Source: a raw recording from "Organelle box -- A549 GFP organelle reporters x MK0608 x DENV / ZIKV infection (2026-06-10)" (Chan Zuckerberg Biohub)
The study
Live A549 human lung adenocarcinoma cells carrying a GFP organelle marker and an mCherry virus reporter are filmed with or without dengue or Zika virus, and with MK-0608 (an inhibitor of viral genome replication) or its solvent DMSO. This field is dengue virus with DMSO; other movies with this marker show uninfected and MK-0608-treated wells.

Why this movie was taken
It is one of 16 fields of this condition in a collection comparing infection and drug arms; it was not chosen for what it shows. Top left: GFP-SEC61B (endoplasmic reticulum), maximum projection that may not span the whole cell depth. Top right: label-free phase, one plane. Bottom left: mCherry pAL40, a dengue infection sensor; from general knowledge, such sensors are ER-anchored and enter the nucleus once cut by viral protease. Bottom right: merge, GFP green, mCherry magenta. Spinning-disk confocal, 0.352 µm per pixel; 4 frames at 0, 6, 12 and 18 h after the first, which was a few hours after virus addition; dose not given. Gamma 0.7, fixed contrast; bright parts can saturate. No bleaching, drift or focus correction. Cells may move, divide or detach between frames.

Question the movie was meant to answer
Do the distributions of the ER marker and the sensor, or the cells' appearance, change over 18 h, and in which cells?

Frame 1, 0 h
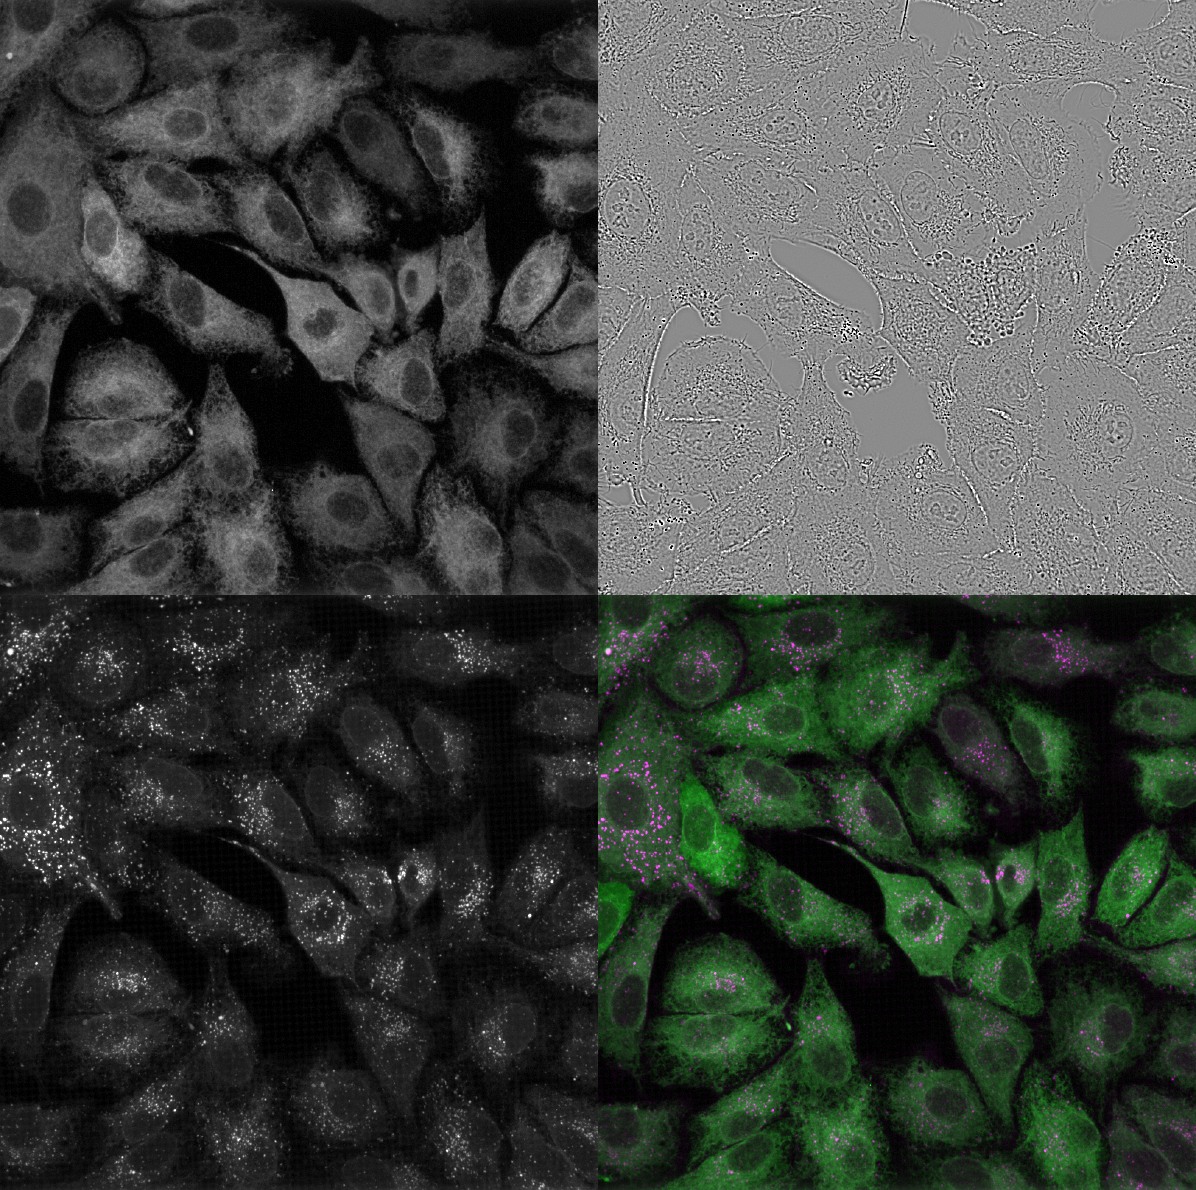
These A549 cells are ER-rich lung epithelial cells, and the ER is where dengue virus builds its replication factory. SEC61B, a subunit of the channel that feeds new proteins into the ER, marks that membrane. Dengue's RNA genome is translated there into a polyprotein, which the viral NS2B-NS3 protease helps cut, and in other work dengue replicates in ER concentrated beside the nucleus [PMC10754076]. The sensor probably sits on the same membrane until the protease frees mCherry to enter the nucleus, as a similar ER-anchored reporter does in dengue-infected U2OS cells [PMC9640912]. With only DMSO present, nothing blocks genome replication.

For now the cells show no clear sign of viral protease activity. Away from puncta, most nuclei are slightly dimmer than, or about equal to, their cytoplasm in the sensor channel, as in uninfected wells. SEC61B outlines nuclear envelopes and spreads into lacy peripheral networks, with no obvious compact perinuclear mass. Its level varies between neighbours, probably reflecting expression differences.

Most cells also hold sensor puncta, often beside the nucleus, that SEC61B does not match. These are probably lysosomes holding acid-resistant mCherry, or sensor aggregates; uninfected cells carry them too, so puncta alone should not be read as infection. The cells are mostly spread and attached, with gaps between them, and a few are coarsely granular in phase. One central cell has lost its lacy ER and shows an irregular ER-free patch with no nuclear rim, ringed by puncta, so it is perhaps entering mitosis.

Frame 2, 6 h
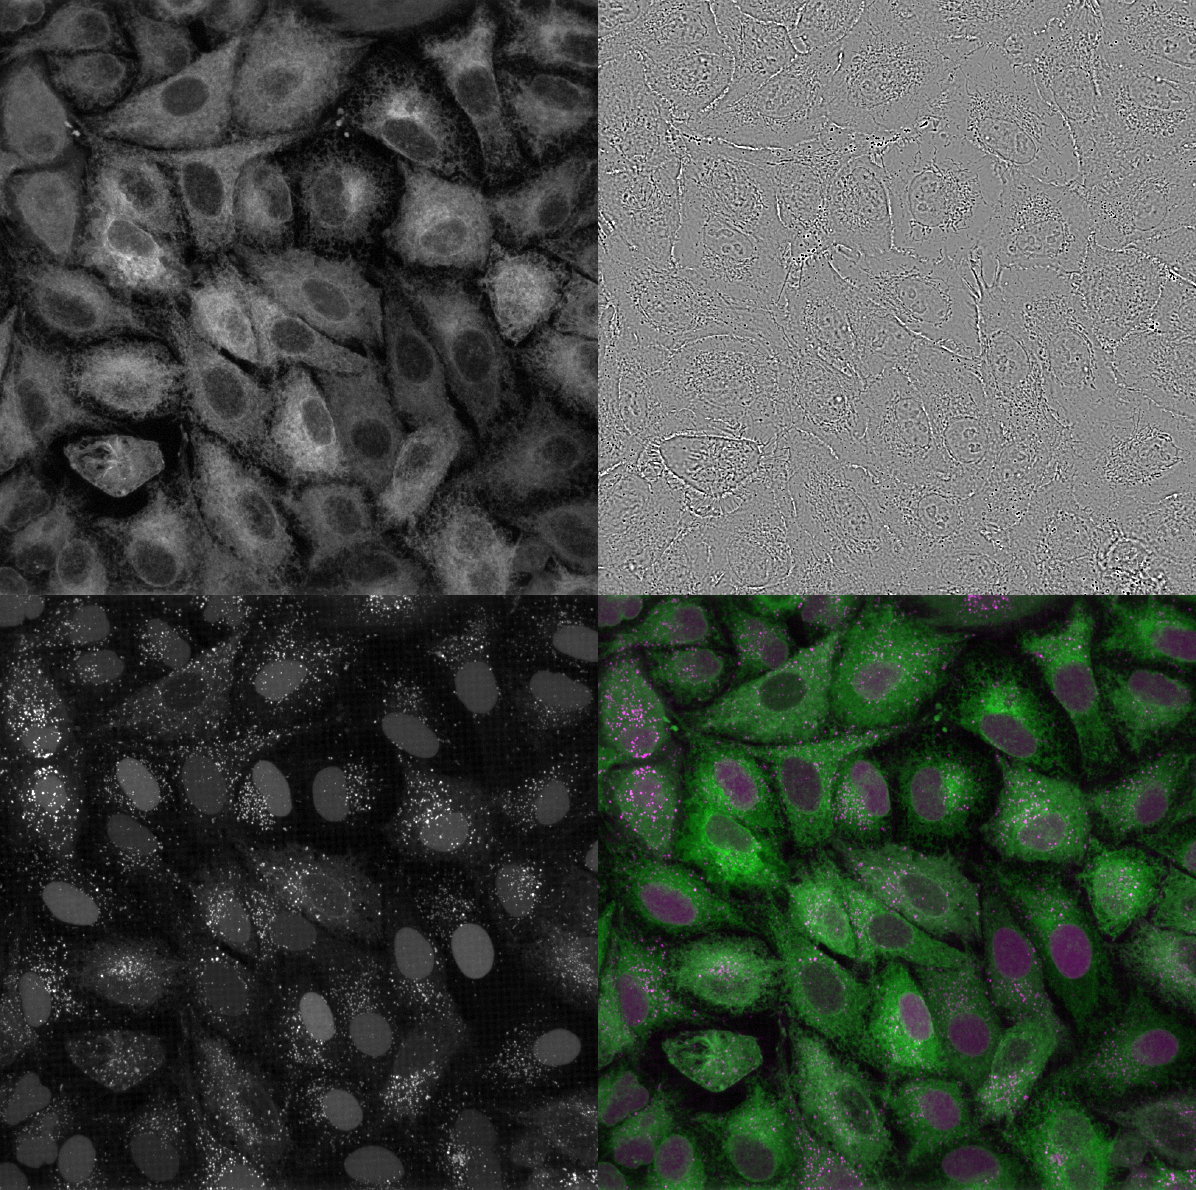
Dengue protease has probably become active in many of these cells, cutting the sensor so that mCherry leaves the ER and enters the nucleus. Nuclei that earlier were no brighter than their cytoplasm now hold smooth, even sensor signal in well over half the cells. The cells with the brightest nuclei keep little cytoplasmic haze, which fits relocation of existing sensor rather than new synthesis alone. Uninfected wells of the same experiment show no such filling at this time, which argues against background cleavage. Dengue-infected wells given MK-0608 show almost none either, so cleavage this early probably depends on genome copying to supply enough viral polyprotein.

The response is uneven: neighbours range from bright to still-dark nuclei, probably reflecting differences in viral entry time, dose or sensor level. Puncta do not predict it, since some of the brightest nuclei have few puncta nearby.

SEC61B still outlines nuclei and a continuous network. A few cells concentrate it beside the nucleus, but similar patches existed earlier, so remodelling is unproven. The cells have moved and closed most gaps. One contracted cell has no nuclear rim, ER streaks converging on a point and retraction fibres around its edge, so it is probably in mitosis; similar cells appear in other wells.

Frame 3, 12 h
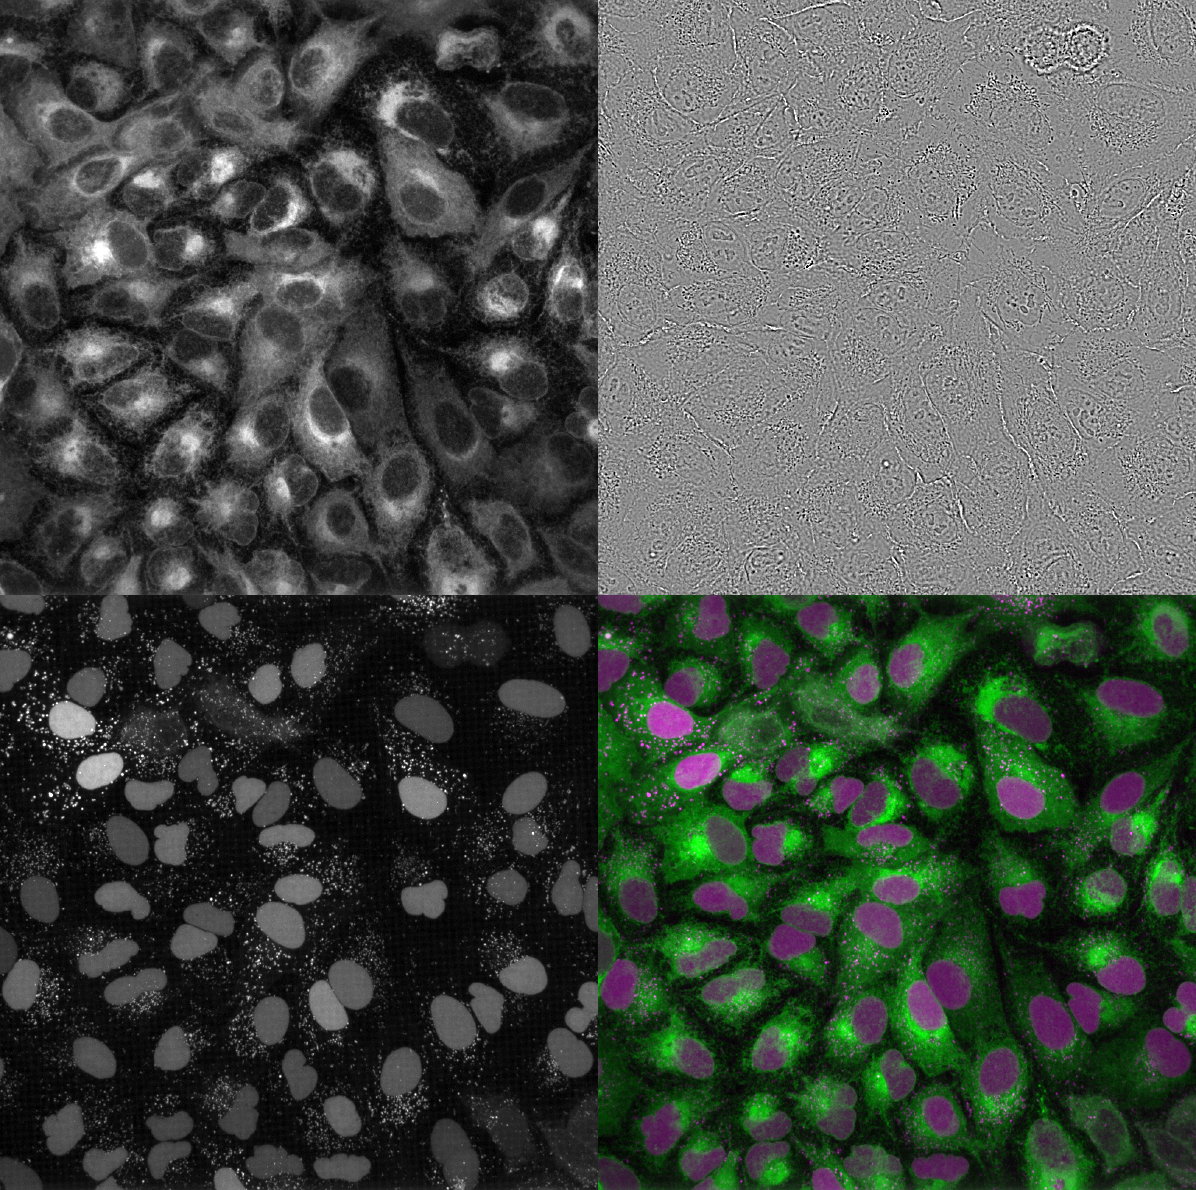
Dengue infection has probably moved from polyprotein processing to rebuilding of the ER. In many cells SEC61B has now gathered into a dense mass on one side of the nucleus, leaving a thinner peripheral network. Uninfected wells have become just as crowded by now without forming such masses, so crowding or contraction alone does not explain them. Dengue replicates in perinuclear ER of this kind in other work [PMC10754076], but SEC61B cannot show replication itself. Many nuclei beside the masses are indented or lobed, often toward the ER, though some were already lobed at 6 h and uninfected nuclei can be indented too, so pressure from the mass is only one possible cause.

Sensor cleavage has spread to nearly every cell, and the cytoplasmic haze has faded as the nuclei filled. The few nuclei still dark, including two neighbours with cytoplasmic sensor haze, belong to cells with evenly spread ER, linking the two changes. Some cells with sensor-filled nuclei also keep spread ER, among them several of the brightest nuclei, so cleavage probably comes first.

The cells look smaller and more crowded, which is probably ordinary growth, since uninfected cultures do the same. One cell is pinching in two, so division continues; its diffuse sensor is ambiguous because mitosis opens the nuclear envelope.

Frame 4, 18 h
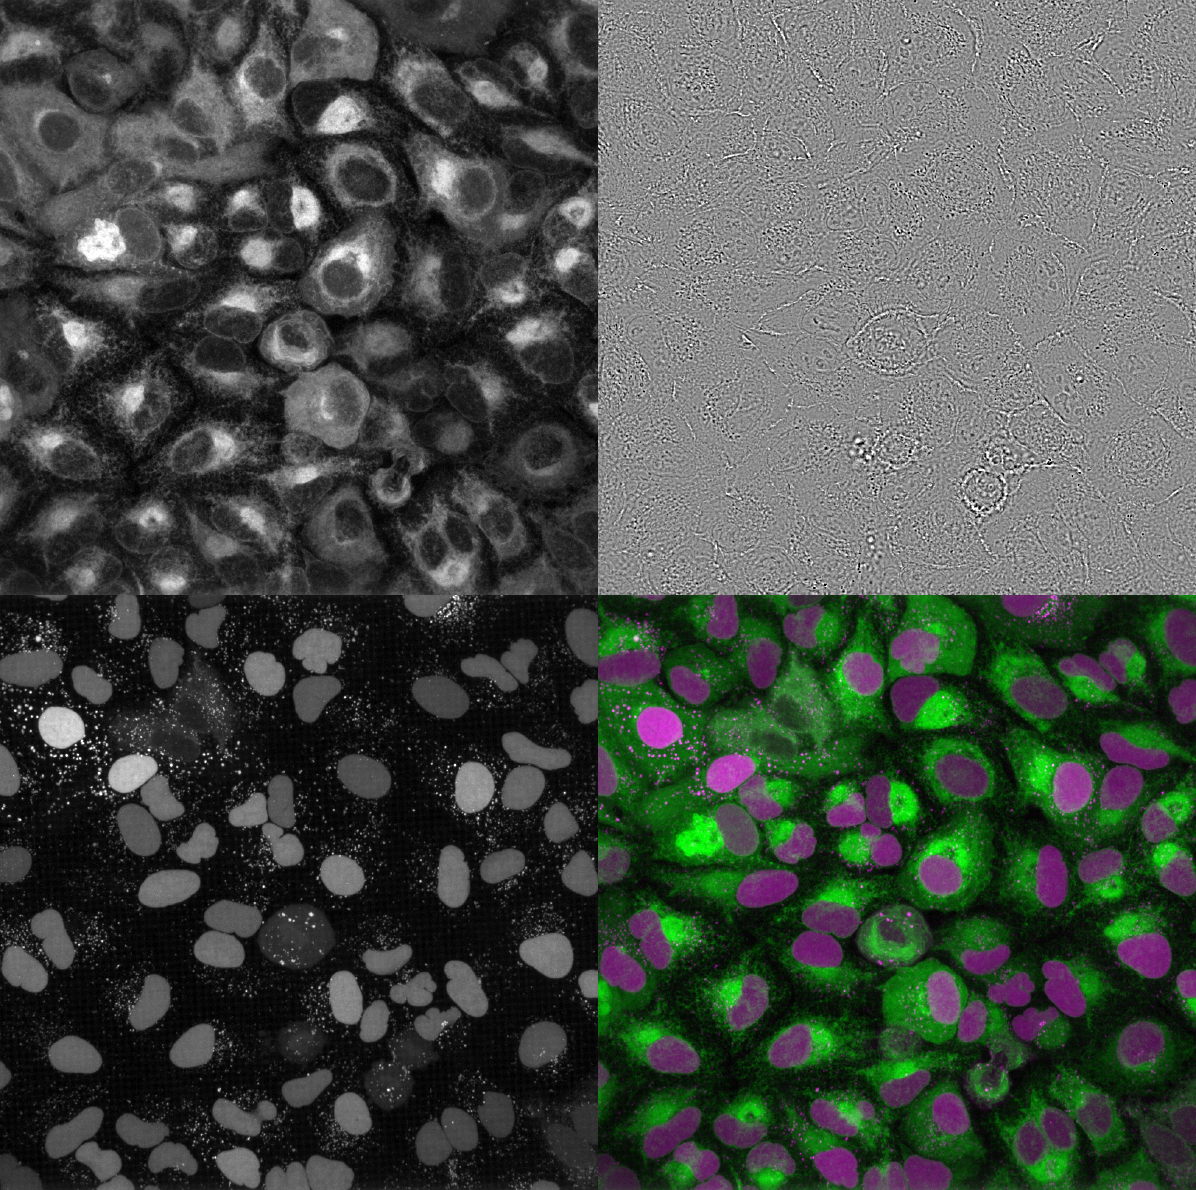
Dengue-associated ER rebuilding persists and advances only modestly: the gathered SEC61B is brighter and more sharply bounded in some cells, while the typical cell looks much as it did at 12 h and its peripheral network stays thin. Uninfected cells at this time have no such masses, and dengue-infected cells given MK-0608 gather their ER only weakly although most of their nuclei are now sensor-filled. Protease activity alone is therefore not enough, at least at first; the masses probably need more viral protein and genome copying, or simply more time after cleavage. Several masses sit in the hollow of a bent or lobed nucleus, and a few surround a SEC61B-poor centre. That centre may be the centrosome-Golgi region, since West Nile and Zika membranes gather at the microtubule-organizing centre in A549 cells [PMC13288479], or viral membranes that exclude this marker.

Two adjacent cells still have dark nuclei, cytoplasmic sensor haze and evenly spread ER, probably the same pair as at 12 h, so they seem uninfected or very late. The two brightest sensor nuclei lie in cells with spread ER, but other bright nuclei sit beside dense masses. Nuclear brightness therefore does not track ER rebuilding here and probably owes much to how much sensor each cell expresses.

One rounded cell holds diffuse sensor and ER encircling a cleared centre, which fits mitosis. Smaller rounded, bubbly cells nearby, with dim diffuse sensor, may be dying. Most infected-looking cells remain attached, so widespread killing has not begun.

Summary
Dengue virus translates its polyprotein at the ER, and its protease should cut the ER-anchored sensor, releasing mCherry into the nucleus. At 0 h, nuclei were no brighter than cytoplasm in the sensor channel, much as in uninfected cells, and SEC61B formed nuclear rims and broad networks. By 6 h, well over half the nuclei held smooth sensor signal, probably because viral protease had become active, while the ER was largely unchanged. By 12 h, nearly all nuclei were filled, and in many cells SEC61B had gathered into a dense mass beside the nucleus, often an indented or lobed one, leaving a thin peripheral network. At 18 h the masses persisted, brighter and better bounded in some cells but little changed in most. The order, cleavage first and ER gathering later, fits viral protein production followed by membrane remodelling, which other work ties to replication [PMC10754076]; SEC61B reports neither replication nor virus release. Some cells still divided and a few rounded, but most stayed attached, so infection changed cell organisation before any widespread killing.

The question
Largely answered. Both distributions change: the sensor enters nuclei in most cells by 6 h and nearly all by 12 h, and SEC61B gathers beside the nucleus in many cells at 12 and 18 h. Two uninfected DMSO fields show neither change through 18 h, so dengue is the likely cause. In two dengue fields with MK-0608, sensor entry is delayed, appearing mainly at 12 to 18 h, and the ER gathers only weakly. Genome replication therefore probably speeds the first change and drives the second, although the ER may simply lag cleavage there too. Crowding increases without virus as well, and indented nuclei also occur in uninfected and drug-treated cells, so neither marks infection. The exceptions are a few cells, including an adjacent pair at 12 and 18 h, with dark nuclei and spread ER; some sensor-positive cells also keep spread ER. Few wells were compared, and six-hour gaps and cell movement prevent following most individual cells, so the sequence is inferred from the population.

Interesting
1. Many SEC61B masses lie in the hollow of an indented or lobed nucleus. Compacted ER, or a cytoskeletal cage around it, may push on the nucleus, or the mass may settle where the nucleus was already bent; some nuclei were lobed at 6 h, before the masses. How the mass gathers is also unsettled: in other work Zika compartments moved without microtubules [PMC10754076], whereas in A549 cells West Nile and Zika clustering at the centrosome region needed them and acquired a vimentin cage [PMC13288479]. Lamin and tubulin imaging, with brief nocodazole before or after the masses form, would separate these.

2. Adjacent cells with dark nuclei persist among infected-looking neighbours. They could be sisters sharing low receptor levels or an interferon response, or simply have escaped infection. The pattern is clear, the explanation a guess. Staining for viral envelope protein, double-stranded RNA and an interferon-induced protein would separate these; lineage tracking would test kinship.

3. Sensor puncta dim by about a fifth over 18 h, but they do so equally in uninfected wells, so bleaching or culture age probably explains that. Their summed signal, however, falls by roughly a quarter to a third in two dengue fields and rises by about a fifth to a quarter in two uninfected ones. Early cleavage may divert sensor from lysosomes. Confidence is low with so few fields; LAMP1 staining and a cleavage-resistant sensor would test it.

